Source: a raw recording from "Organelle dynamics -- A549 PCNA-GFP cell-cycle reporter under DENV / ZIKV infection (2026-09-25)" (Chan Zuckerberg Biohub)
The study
Live A549 human lung adenocarcinoma cells, endogenously tagged with PCNA-GFP, were left uninfected or infected with dengue or Zika virus at MOI 5 (70,000 cells seeded per well) and imaged in 3D on the mantis label-free and light-sheet microscope. There are 33 fields per condition, one well each.

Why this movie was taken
It is one field of the dengue well (C3), in a collection made to follow organelle and cell-cycle markers during infection; it was not chosen for what it shows. Left: PCNA-GFP (white), which reports DNA replication foci in S phase. Right: label-free phase of the same field, one plane. There are 91 frames, 30 min apart, from 3 to 48 h after infection; virus was added before filming. Scale 0.227 µm per pixel. No channel reports which cells are infected. Fluorescence is a projection that may not span the cells' whole depth, reduced in size, with fixed contrast and gamma 0.55; the brightest parts can saturate. Bleaching, drift and focus are uncorrected. Fields of one well may overlap, so they are not independent replicates. Uninfected (C2) and Zika (C4) movies share the layout.

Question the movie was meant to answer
What happens to the PCNA-GFP signal, cell division, and the shape and survival of cells over time in a dengue-exposed culture, and does it differ from uninfected cells?

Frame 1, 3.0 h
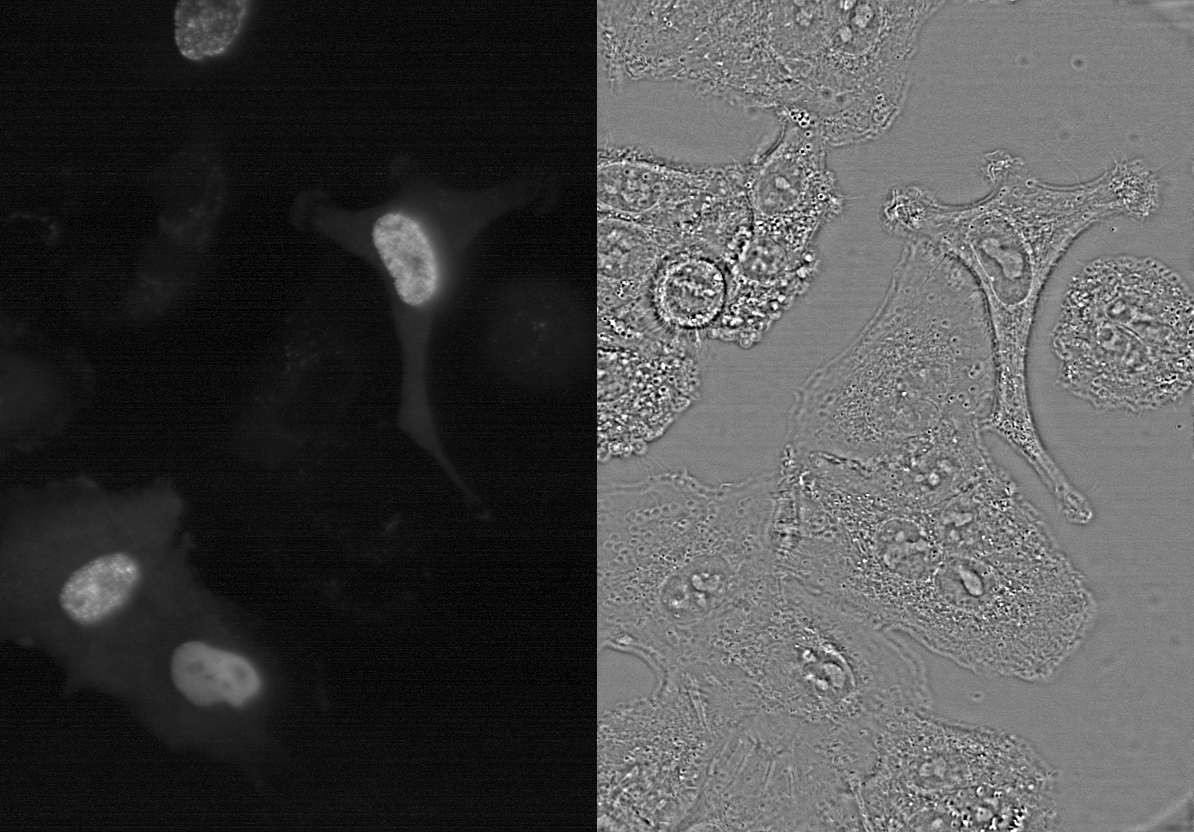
These are A549 lung epithelial cells, three hours after dengue virus was added. PCNA is the sliding clamp that holds DNA polymerases on their template. In S phase it gathers at replication sites, and outside S phase it spreads through the nucleoplasm, so the tagged protein reports the cell-cycle stage. Dengue enters by endocytosis and copies its RNA on ER membranes in the cytoplasm. In other work, new virions usually appear only after most of a day, so little virus-driven change is expected yet. The movie will test whether cells keep replicating, dividing and surviving, though nothing here marks which ones are infected.

The tagged cells are out of step. Three nuclei carry grainy or punctate PCNA, consistent with S phase: one at the upper edge, one in the branched cell and one at lower left. The neighbour of the last holds smooth PCNA that spares its nucleoli, fitting G1 or G2. Many other cells with clear nuclei in phase show almost no nuclear signal, probably because they express little or no tagged protein, so their cycle stage cannot be read.

Most cells are spread and attached with intact nuclei and nucleoli. The branched cell extends ruffled protrusions, suggesting active motility. One rounded cell in the left cluster has lost its nuclear outline and holds a central band resembling a metaphase plate, so it is probably in mitosis.

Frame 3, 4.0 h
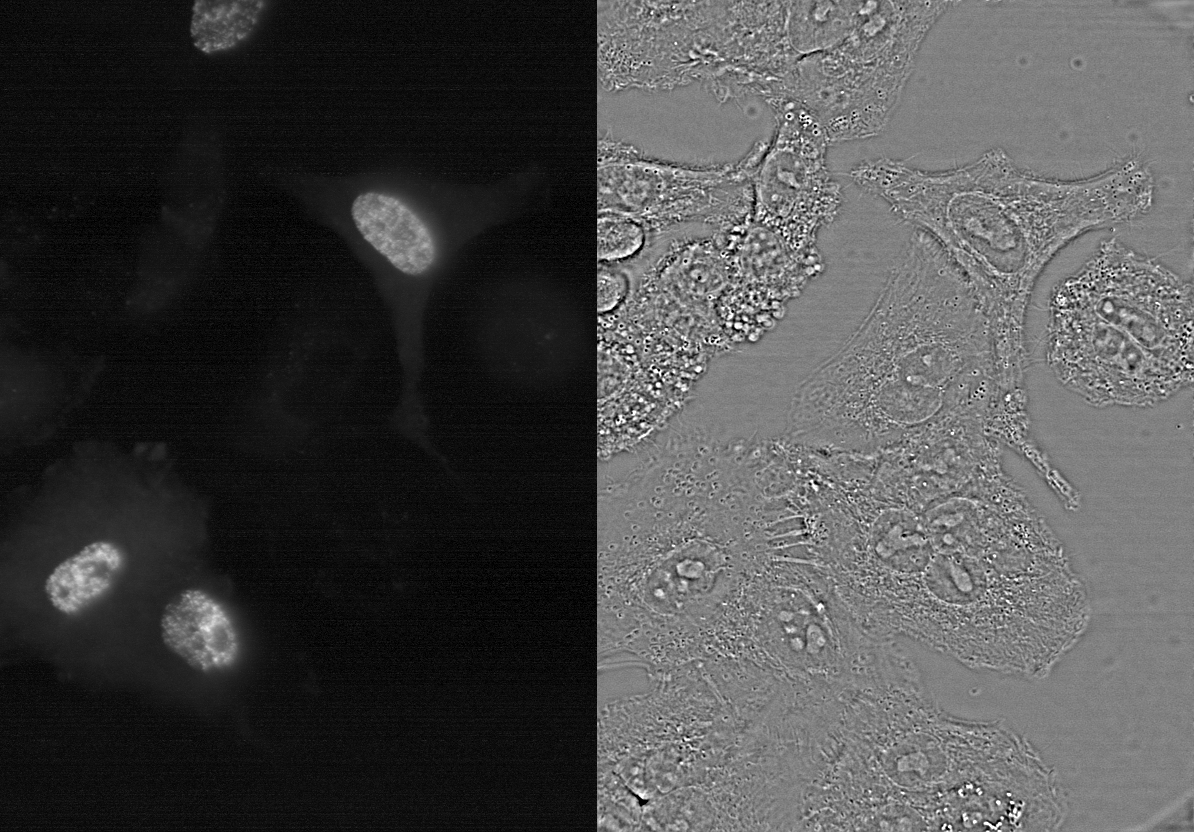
One tagged cell enters S phase. At 3.0 h the lower-left neighbour held smooth PCNA; its nucleus turned faintly grainy within half an hour and is now filled with many fine foci. This fits clamps being loaded as replication origins fire across the genome, so the earlier "G1 or G2" becomes late G1. DNA repair can also recruit PCNA, but such widespread foci fit early S better. The cell beside it, already grainy, now shows sharper foci, though focus may contribute. The two may be sisters running about an hour apart. Commitment to S phase normally comes hours before, so this shows that replication can start after exposure, not that the virus drives it.

The left cluster divides. Its rounded cell becomes two joined bodies by 3.5 h, and at 4.0 h two flattened cells with clear nuclei occupy the same place, as daughters leaving mitosis would. A second cell, at the cluster's outer side, draws in at 3.5 h, and two rounded profiles now stand there, probably a second division. The branched cell's ruffled tips flatten and its body broadens as its tail shortens, suggesting continued spreading and migration.

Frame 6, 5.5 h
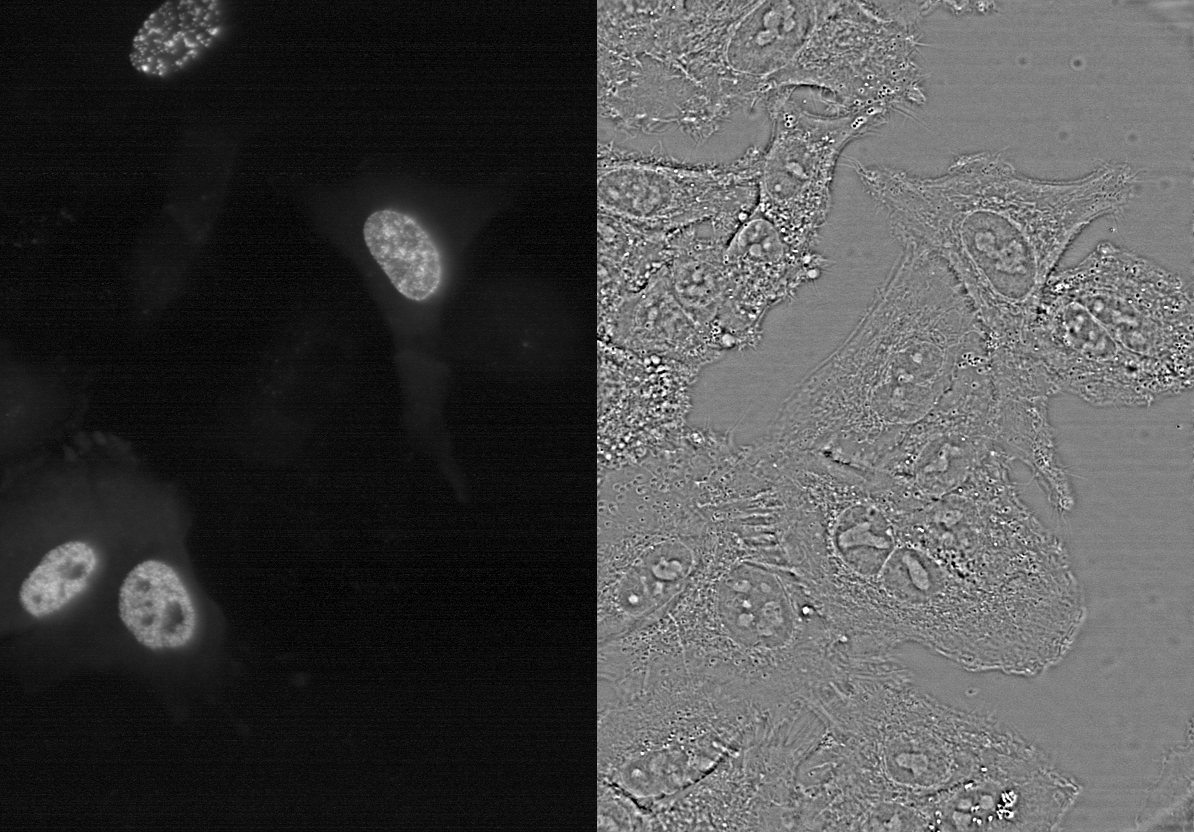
Replication continues, and the tagged cells now separate into different parts of S phase. The upper-edge nucleus has progressed furthest: its PCNA grain resolves into fewer, larger, brighter foci scattered across the nucleoplasm, with some at the rim. This fits a shift from early-replicating euchromatin to later-replicating, more compact chromatin in mid-to-late S. The lower-left pair stays in an early-S pattern, with dense fine foci sparing the nucleoli. The later starter has caught up in appearance, and its nuclear area has grown by about a third since 3.0 h, as expected while chromatin decondenses and duplicates. They may be sisters, or two nuclei of one binucleate cell, since they appear to share a cytoplasmic haze. The branched cell keeps a mottled S-phase pattern with slightly coarser patches.

In the left cluster, the second pair of rounded profiles flattens by 4.5 h, as daughters respreading after mitosis would, which strengthens the reading of a second division. The branched cell now touches its right-hand neighbour. No cell visibly dies, so early exposure has not halted replication here.

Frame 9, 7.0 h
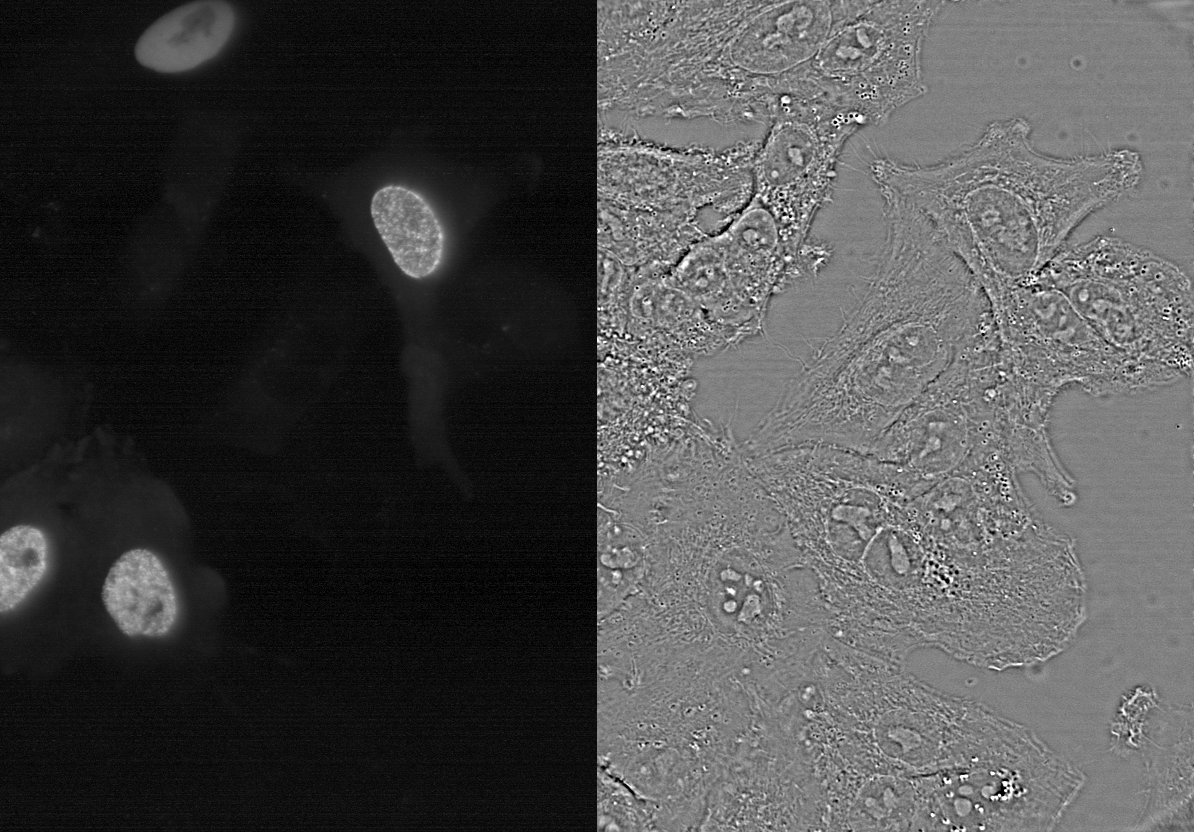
The upper-edge cell finishes replication and enters G2. Its coarse PCNA foci at 5.5 h are gone by 6.0 h, replaced by an even nucleoplasmic signal that spares the nucleoli and stays smooth through 7.0 h. The clamps have probably been unloaded from completed DNA and returned to the soluble pool, so the 5.5 h pattern was late S rather than mid S. If its cycle is normal, mitosis should follow within several hours.

The branched cell moves deeper into S phase. Its internal patches give way to finer foci and a bright nuclear rim, as expected in mid S when replication reaches heterochromatin at the lamina. The lower-left pair still shows the dense early-S pattern, so neither has stalled visibly. Its nuclei drift outward together and move slightly apart, which does not settle whether they share one cell.

No cell visibly divides or dies. S phase can therefore be completed after exposure, though this cell's infection status is unknown.

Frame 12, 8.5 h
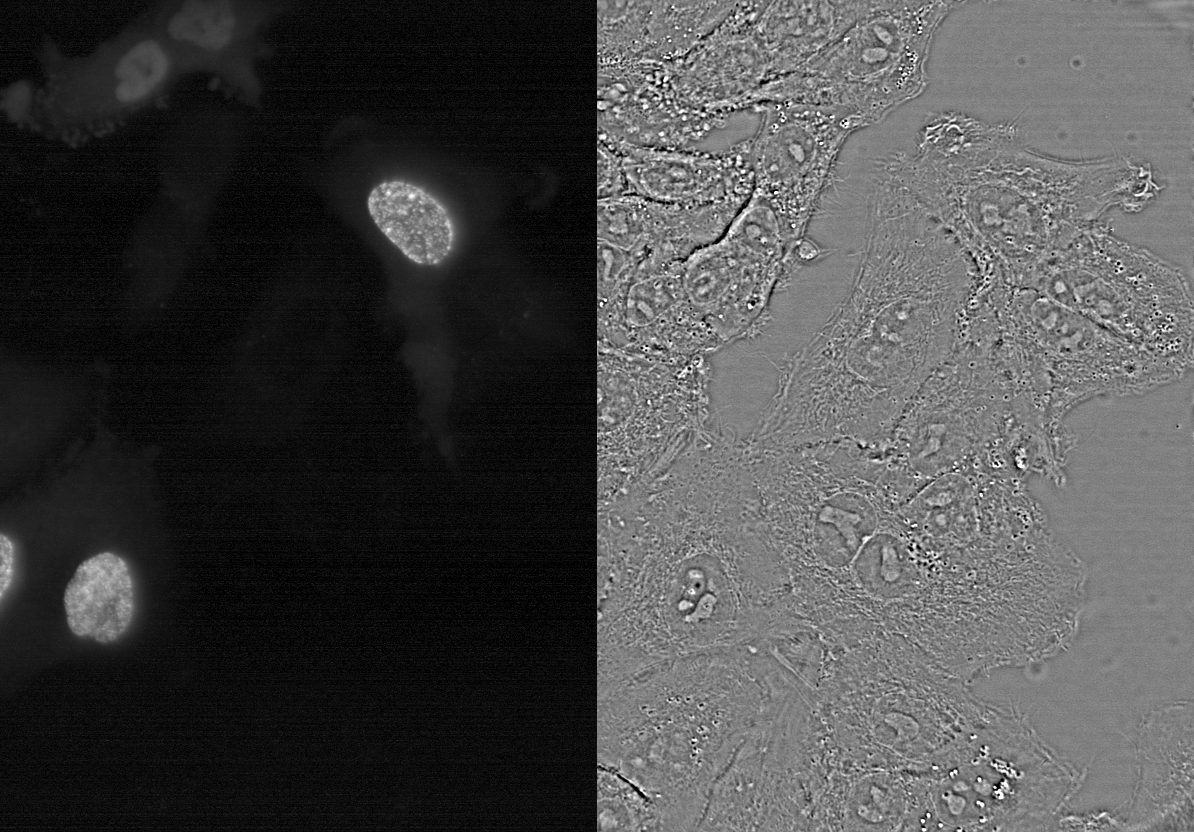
The upper-edge cell goes through mitosis. By 7.5 h, PCNA has lost its nuclear confinement and spread evenly through the cell as it rounds, which fits nuclear envelope breakdown. By 8.0 h there are two rounded daughters, and by 8.5 h both are flattening with ragged, adhesive-looking edges. PCNA is gathering again in their nuclei, as expected when new envelopes restore nuclear import. The signal is smooth and dim, probably because the protein is shared between two cells and partly still cytoplasmic, and G1 needs no replication clamps. Replication ended by 6.0 h, so G2 lasted only about one to two hours, shorter than the "several hours" I expected.

The branched cell's foci become fewer, larger and brighter while its rim stays marked, fitting mid-to-late S. It ruffles at its upper tips as its tail thins. The lower-left pair keeps fine foci as it drifts out of the field. A left-cluster cell also rounds briefly at 7.5 h and flattens, possibly another division. No death is visible.

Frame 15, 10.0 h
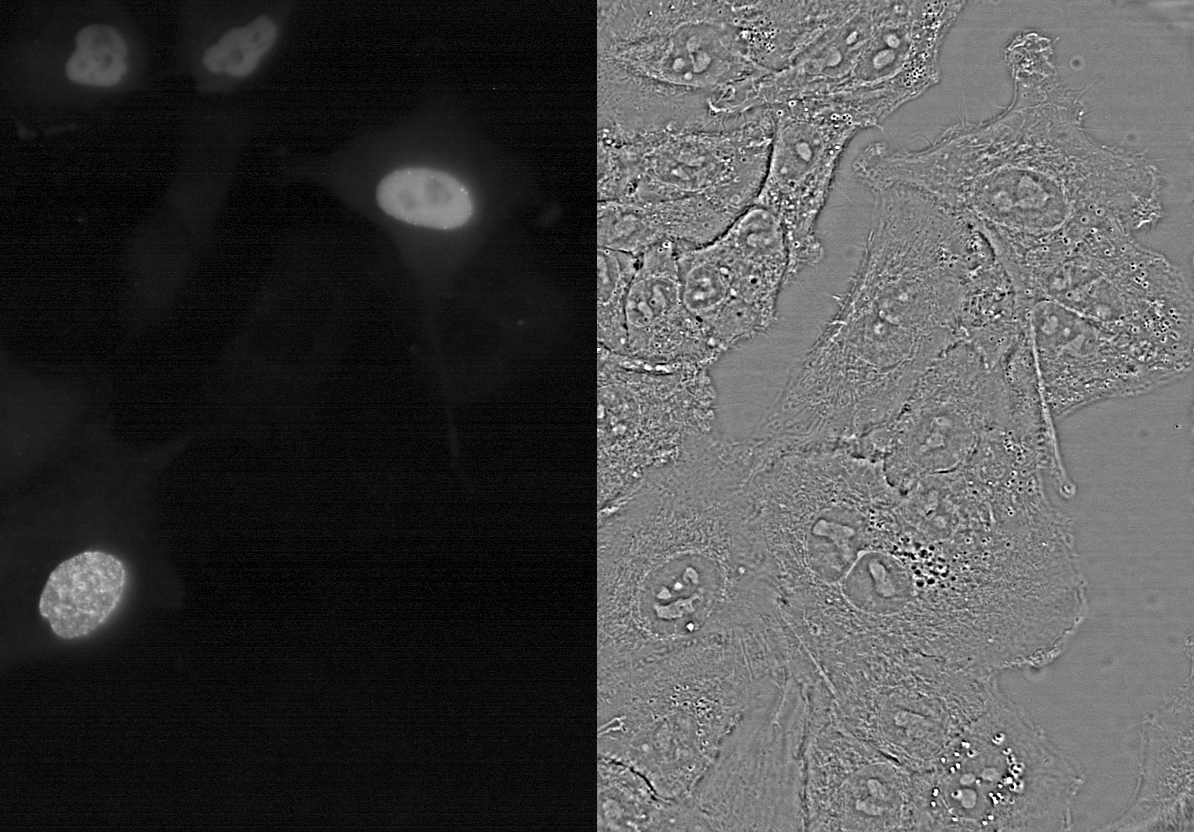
The branched cell finishes replicating its DNA and enters G2. Its PCNA condenses into fewer, brighter foci through 9.5 h, the late-S pattern of slow-replicating compact chromatin, then disperses within half an hour into a smooth signal that spares the nucleoli. A few dots persist at the nuclear rim, probably the last clamps still being unloaded. It was already replicating at 3.0 h, so its S phase lasted at least 6.5 h. If its G2 matches the upper-edge cell's, it should round up within about two hours.

Its cytoplasm advances behind ruffling protrusions while the tail thins to a straight strand, suggesting slow rear detachment. The upper-edge daughters flatten and separate, with PCNA now concentrated in their nuclei, consistent with restored import and G1. The remaining lower-left nucleus gains a brighter rim and mottled foci, moving toward mid-S; its partner has left the field.

Dark granules gather beside the paired central nuclei, possibly lipid droplets or endosomes, though focus may contribute. No cell visibly dies.

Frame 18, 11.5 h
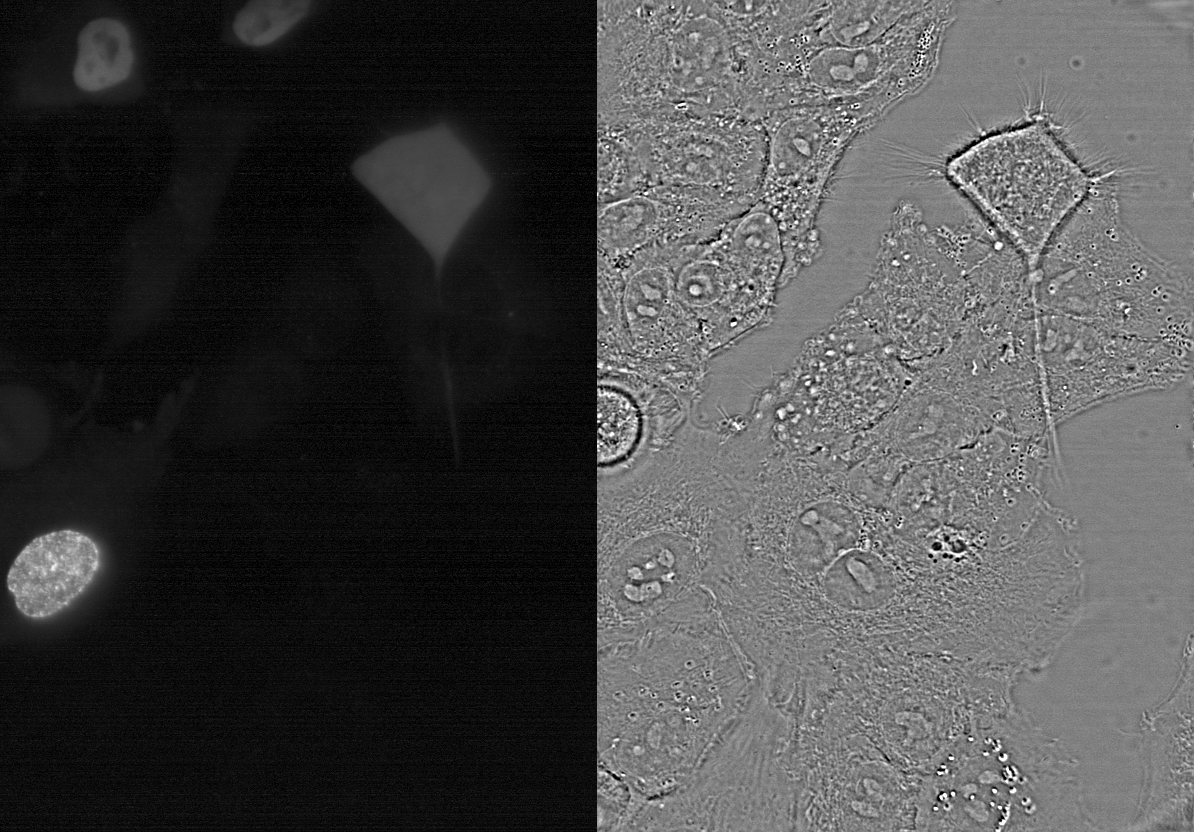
The branched cell enters mitosis, as predicted. PCNA stays smooth and nuclear through 11.0 h, then fills the whole cell by 11.5 h as nuclear envelope breakdown releases it. The cell has drawn in to a kite shape, leaving retraction fibres and its long tail still attached. Its G2 lasted about 1 to 2 h, close to the upper-edge cell's, so neither shows a prolonged G2 arrest.

The spread cell beside it loses a clear nucleus by 10.5 h, contracts sharply onto retraction fibres by 11.0 h, and by 11.5 h two granular, flattening bodies occupy its place. This fits a rapid division with daughters respreading, though its faint PCNA cannot confirm it. A left-edge cell rounds up by 11.0 h and stays round, so it is probably mitotic, with detachment still possible; its dim signal was already diffuse before rounding and does not report envelope breakdown.

The lower-left nucleus keeps its rim while its foci grow coarser, suggesting progress through mid-S. The upper-edge daughters remain smooth, consistent with G1. No death is evident.

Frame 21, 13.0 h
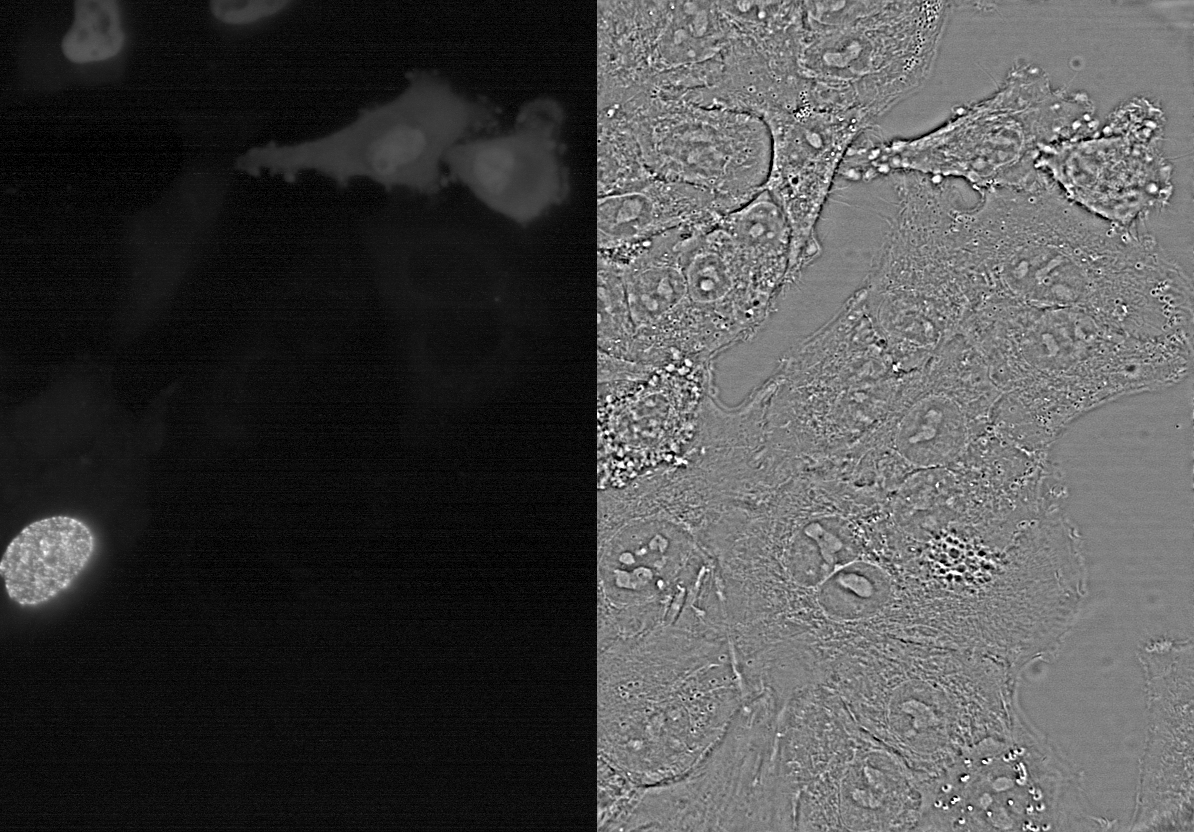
The branched cell completes mitosis. By 12.0 h it has drawn up into two blebbing lobes with a furrow between them, as expected when actomyosin contraction splits the cell and cortical pressure pushes out blebs. Its tail no longer connects, leaving a small PCNA-containing remnant behind. By 12.5 h the daughters are separate and respreading, one extending a blebbing protrusion toward the left cluster. Its nucleus regains PCNA first and its sister's is clear by 13.0 h, though much protein remains cytoplasmic, so nuclear import is still recovering in early G1.

The left-edge round cell blebs at 12.0 h, then spreads, favouring mitotic exit over detachment, but no second daughter is visible. The two granular bodies of 11.5 h flatten and smooth, strengthening the division reading.

The lower-left nucleus keeps its rim and bright foci: still in S phase after at least 9 h, longer than the branched cell's observed minimum of 6.5 h. The granules beside the paired nuclei spread into a larger cluster, possibly lipid droplets. No death is evident.

